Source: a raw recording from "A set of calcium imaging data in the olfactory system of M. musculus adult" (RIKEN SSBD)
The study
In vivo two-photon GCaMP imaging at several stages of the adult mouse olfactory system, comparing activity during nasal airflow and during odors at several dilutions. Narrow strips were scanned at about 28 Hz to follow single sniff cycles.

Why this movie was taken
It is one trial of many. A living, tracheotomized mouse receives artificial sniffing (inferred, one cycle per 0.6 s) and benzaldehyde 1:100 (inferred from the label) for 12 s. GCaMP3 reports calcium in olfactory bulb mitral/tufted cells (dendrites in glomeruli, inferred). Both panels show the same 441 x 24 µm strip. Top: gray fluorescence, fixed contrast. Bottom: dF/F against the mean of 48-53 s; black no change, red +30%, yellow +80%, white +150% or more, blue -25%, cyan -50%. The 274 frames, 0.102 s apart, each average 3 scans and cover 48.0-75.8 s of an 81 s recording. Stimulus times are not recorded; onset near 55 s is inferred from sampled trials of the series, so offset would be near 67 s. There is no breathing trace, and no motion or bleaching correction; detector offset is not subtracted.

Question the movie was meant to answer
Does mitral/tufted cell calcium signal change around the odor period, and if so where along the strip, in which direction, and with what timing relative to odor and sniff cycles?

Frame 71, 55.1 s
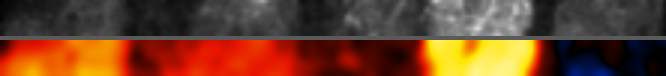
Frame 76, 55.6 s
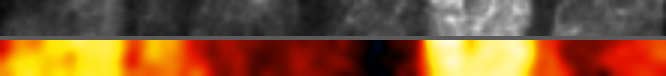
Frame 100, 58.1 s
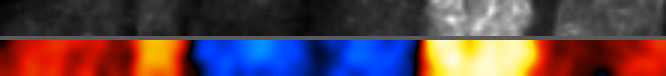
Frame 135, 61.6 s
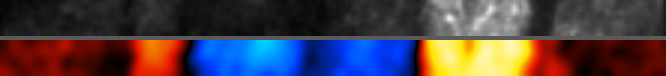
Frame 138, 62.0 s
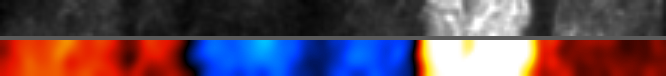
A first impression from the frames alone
Narrow neuropil alternates with its neighbours during odor, then pulses in step afterward. Seen: during odor it peaks at the left-end troughs (brightest at 57.5, 58.1, 61.6, 62.3, 63.5 and 67.0 s, weak at 63.1-63.9 and 66.2 s), 0.35-0.4 s after the strong responder. From about 68 to 70 s its small pulses (about 10%) coincide with those of the strong glomerulus. Inference: odor strength or recruited inhibition may set its sniff phase, or it contains two inputs with different latencies. Scattered light from its neighbour cannot explain a signal that is highest when the neighbour is lowest, but could contribute to the in-step phase.

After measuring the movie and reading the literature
Small bulb patch switches sniff timing after odor
In one field of a mouse's olfactory bulb, a patch about 24 µm wide lights up about half a sniff away from its strongly responding neighbours while benzaldehyde is present, then in step with them for a few seconds once it ends, in all four trials examined; the cause is untested.

What sets the timing cannot be tested with these files: there is no airflow trace, second dilution, slower sniffing or inhibition block.

What is seen is clear. During benzaldehyde, the left and strong glomeruli pulse nearly together, once per 0.6-s sniff. A patch about 24 µm wide beside the left glomerulus peaks about 0.35 s after the strong one, near its neighbour's troughs. Counted sniff by sniff, this holds in 68 of 68 odor windows across four trials (302-417 ms). After odor the patch is within 35 ms of the strong glomerulus in 16 of 16 windows. The windows overlap through detrending, and all four trials show one field, so this is one patch seen repeatedly.

The patch is distinct: sniff-locked amplitude drops in the dark gaps on both sides, and phase jumps at the left one. At odor end in the main trial it gives a last late pulse at 67.06 s; its next peak, at 67.95 s, falls on the strong glomerulus's peak. The in-step pulses fade over about four seconds while the strong glomerulus continues. Within odor, the main trial's mean response falls 2.5-fold with little lag change, so response strength alone does not choose the phase.

Some measurements are less tidy. Trial 15 has extra early peaks in odor and only weak anticorrelation with its neighbours. In trial 14 the late and early maps match poorly pixel by pixel, r 0.37. Whether the patch is silent early in the first sniff depends on how much background is subtracted, from 0-101 ms to 407-509 ms of onset delay, so I draw nothing from it.

Averaging three scans leaves a synthetic 350 ms lag unchanged. Stray light is a weak account, since post-odor pulses are larger here than in the left glomerulus or gaps, and phase is stable for every background fraction. Deeper out-of-focus tissue remains possible.

For the cause I lean to odor-state-dependent timing, by inhibition or late input, but two interleaved cell groups are about as likely. A delay of about 0.25 s in weak residual odor would look the same as an advance; reported delays are far smaller.

The nearest paper opened, PMC6597857, reports diverse inhalation timing, even within one glomerulus. A near-half-cycle change at odor offset in one compartment was not found in passages read. The likely source, Iwata and colleagues 2017, could not be read and may plot it. I score this as a well-repeated observation, a new case of a known kind, with an open mechanism.

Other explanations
1. Two inputs or cell groups in one compartment, one late in odor and one early afterwards (about 30%). For: timing can differ within one glomerulus (PMC6597857); tufted and mitral cells lock differently (PMC7378796); a raw early shoulder on the first sniff is allowed at low background fractions. Against: late and early maps share a centre within about 1 µm, which does not exclude interleaved dendrites.
2. Residual weak odor lengthens latency by about 0.25 s; with a 0.6-s cycle this looks in-phase (about 15-20%). For: R also peaks 30-40 ms later after odor; dilution delays responses. Against: it must land within 25 ms of a full cycle in 4/4 trial fits and shows no clear progressive delay; published shifts are much smaller.
3. Scattered or out-of-focus light (about 5% for odor phase, 10-15% for post). Against: N's post pulses exceed L's and both gaps' in 4/4; 74-79% remains after subtraction with phase within 10 ms at every background fraction tried; N fades while R persists. Not excluded: deeper tissue.
4. Motion (<5%): sniff-locked edge movement 0.13-0.27 displayed px.
5. Averaging of 3 scans: does not make a lag; a synthetic 350 ms lag returned as 349.9 ms, amplitude 0.96.
6. A fixed late-latency glomerulus explains the odor phase only.

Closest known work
Opened as keyword passages, not whole papers.
Nearest: PMC6597857: artificial inhalation; M/T latencies differ between glomeruli and between cells of one glomerulus; different odors give different dynamics in one glomerulus; feedforward inhibition proposed. Left as new: one compartment changing phase by nearly half a cycle at odor offset; not found in the passages read.
PMC7378796: tufted and mitral cells lock to different sniff phases; mitral cells are said to advance with odor. Here timing is late in odor, early after.
PMC8059884: timing diversity mostly from excitatory input; against an inhibition-only account.
PMC4672005: dilution and adaptation delay responses by milliseconds to tens of milliseconds.
PMC12236928: early excitability window followed by prolonged inhibition; compatible with gating.
PMC6397952: concentration-decrement responses; no phase switch seen.
PMC3610170, PMC5719977: nothing matching with the words used.
Not opened: PMC5179112 (abstract); Iwata 2017 and Fukunaga 2012 (cited only).

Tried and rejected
- My first claim that the early onset shoulder is only background: withdrawn; it depends on the background fraction.
- N's response strength as setter of phase during odor: not supported.
- Light from R or L as source of in-step pulses: not supported.
- Separate late and early sub-regions: not found at 2 µm.
- Baseline phase of N: weak, and it grades into the right neighbour; not used.
- 3-scan averaging, frame repeats, saturation, motion: cannot account for it.

